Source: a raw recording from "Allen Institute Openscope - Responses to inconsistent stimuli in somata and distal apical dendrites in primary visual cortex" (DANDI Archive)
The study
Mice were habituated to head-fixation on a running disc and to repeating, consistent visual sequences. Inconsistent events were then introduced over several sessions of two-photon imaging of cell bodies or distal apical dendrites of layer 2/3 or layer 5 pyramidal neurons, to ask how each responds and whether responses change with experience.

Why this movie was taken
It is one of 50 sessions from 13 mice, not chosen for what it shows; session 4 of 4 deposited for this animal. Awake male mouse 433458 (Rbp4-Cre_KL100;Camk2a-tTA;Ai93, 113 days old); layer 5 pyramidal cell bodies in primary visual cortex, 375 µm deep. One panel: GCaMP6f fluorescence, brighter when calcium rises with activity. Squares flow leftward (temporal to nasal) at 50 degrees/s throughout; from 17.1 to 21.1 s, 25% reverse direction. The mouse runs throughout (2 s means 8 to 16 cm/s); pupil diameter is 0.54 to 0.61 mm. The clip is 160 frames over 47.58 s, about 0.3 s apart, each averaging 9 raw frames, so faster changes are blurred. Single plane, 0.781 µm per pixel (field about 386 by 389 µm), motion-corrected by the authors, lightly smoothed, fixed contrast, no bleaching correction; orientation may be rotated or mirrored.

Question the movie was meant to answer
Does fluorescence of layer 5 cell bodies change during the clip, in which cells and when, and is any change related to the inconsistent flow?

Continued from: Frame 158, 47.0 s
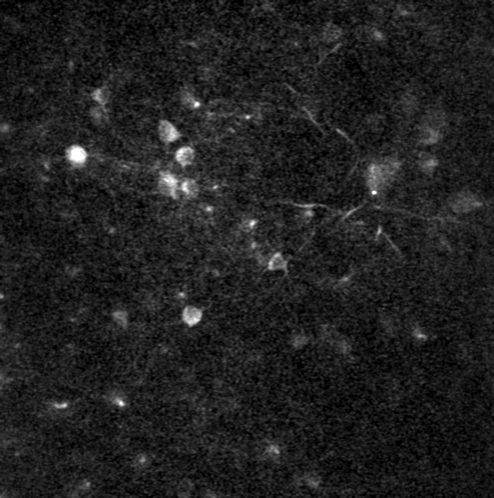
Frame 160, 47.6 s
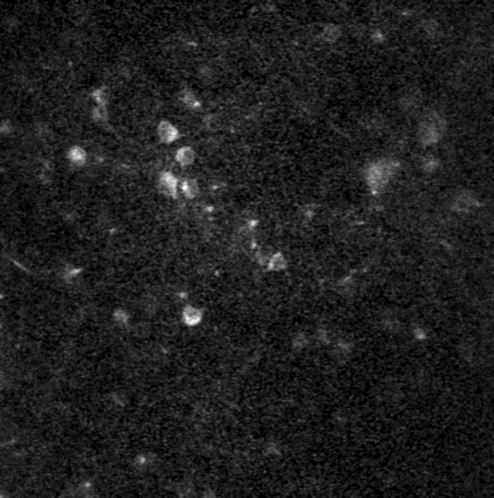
The diffuse neuron's dendrites clear before its soma. The soma's glow is still rising at 47.3 s, when some of the branches have already weakened, and by 47.6 s the branches are essentially gone while the soma has lost only part of its signal. A bright spot at its edge, probably a proximal dendrite, rises and falls with the soma. That the branches appeared with this glow and faded around its peak strengthens the case that most of them belong to this cell. The side cell falls sharply from its 47.0 s peak by 47.3 s and is still declining at 47.6 s, which suggests a short burst with at most a few trailing spikes.

As these fade, a faint cell or thick process below the side cell emerges at 47.3 s and is clear by 47.6 s, when a thin dendrite toward the nearby field edge also lights up; whether they share a parent is unclear. The cluster, triangular neuron and isolated ringed soma change little.

The clip therefore ends as it began, with sparse, staggered firing under uniform flow. Individual cells clearly change, but none can be tied to the reversal from this one trial.

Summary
Layer 5 pyramidal neurons combine local and visual input on basal dendrites with feedback on apical dendrites. Their spikes let calcium in, and GCaMP6f reports the recent total. In this running mouse, sparse activity passed from cell to cell. The upper stacked neuron burst at 3.0 to 3.3 s, with calcium filling a branch over 100 µm long. Two cluster neighbours fired by 11.7 s, then diverged. After a quarter of the squares reversed at 17.1 s, a lower cluster neuron brightened from 17.7 s and peaked at 18.3 s, the triangular neuron peaked at 18.6 s, and others flared later. Uniform flow returned at 21.1 s without visible recruitment. The largest near-coincidence came 10 s later: the isolated ringed, middle cluster and uppermost cluster neurons all burst between 30.8 and 31.4 s. Other strong bursts followed in the upper stacked neuron (36.8 s), a dim neighbour of the isolated one (42.8 s) and a diffuse neuron (47.3 s). Dendrites usually dimmed before somata. Cluster cells kept returning to their resting glow, which argues against bleaching or focus drift as the cause.

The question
The movie answers this partly. Fluorescence clearly changes in individual cells, each on its own schedule: 3.3, 11.7, 18.3, 18.6, 26.0, 31.1 to 31.4, 36.8, 42.8 and 47.3 s show the strongest examples. It does not establish a link to inconsistent flow. Among 28 followed regions, about 8 events began during the four seconds of reversal, against about 7 expected from the whole clip, so there is no population response of any size. The best candidate is the triangular neuron, whose only clear event falls at 18.6 s, but other cells also had a single event at unrelated times. In clips from two earlier sessions of this animal, the cell at its position did not fire during the reversal, and in one it fired about 4 and 1 s before it; the mouse was mostly still there and one flow direction differed, so these are imperfect repeats. One reversal cannot separate a mismatch response from direction tuning, running-related activity or chance, and GCaMP6f often misses single spikes [PMC8060029], so weak or cell-specific responses remain possible.

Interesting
1. The middle cluster neuron and spotted soma began to rise in the same frame at 12.6, 26.0, 32.6 and 46.1 s, four of the middle neuron's ten onsets, where shifting one trace in time gives one or two. Occasional shared input is possible, but confidence is low because the pair was picked by eye and both also fire alone. Faster imaging, the same test over the whole session and paired recordings would settle it.

2. The upper stacked neuron cleared slowly after its 3 s burst but within about 0.6 s after 36.8 s, though long branches filled both times. The first peak was about twice as high, yet even from equal brightness it fell nearly three times more slowly. Trailing spikes or a larger calcium load could explain this. I am moderately confident of the difference, less of its cause. Simultaneous electrophysiology and dendritic imaging would count the spikes.

3. The isolated ringed neuron glowed near its resting level for about 30 s, apart from a brief rise at 0.6 s, then burst from 30.8 s and flared again at 35.9 s. Its glow probably reflects resting indicator signal, so brightness is a poor guide to firing. I am fairly confident. Cell-attached recording, or comparison with a calcium-independent marker, would separate expression from resting calcium.

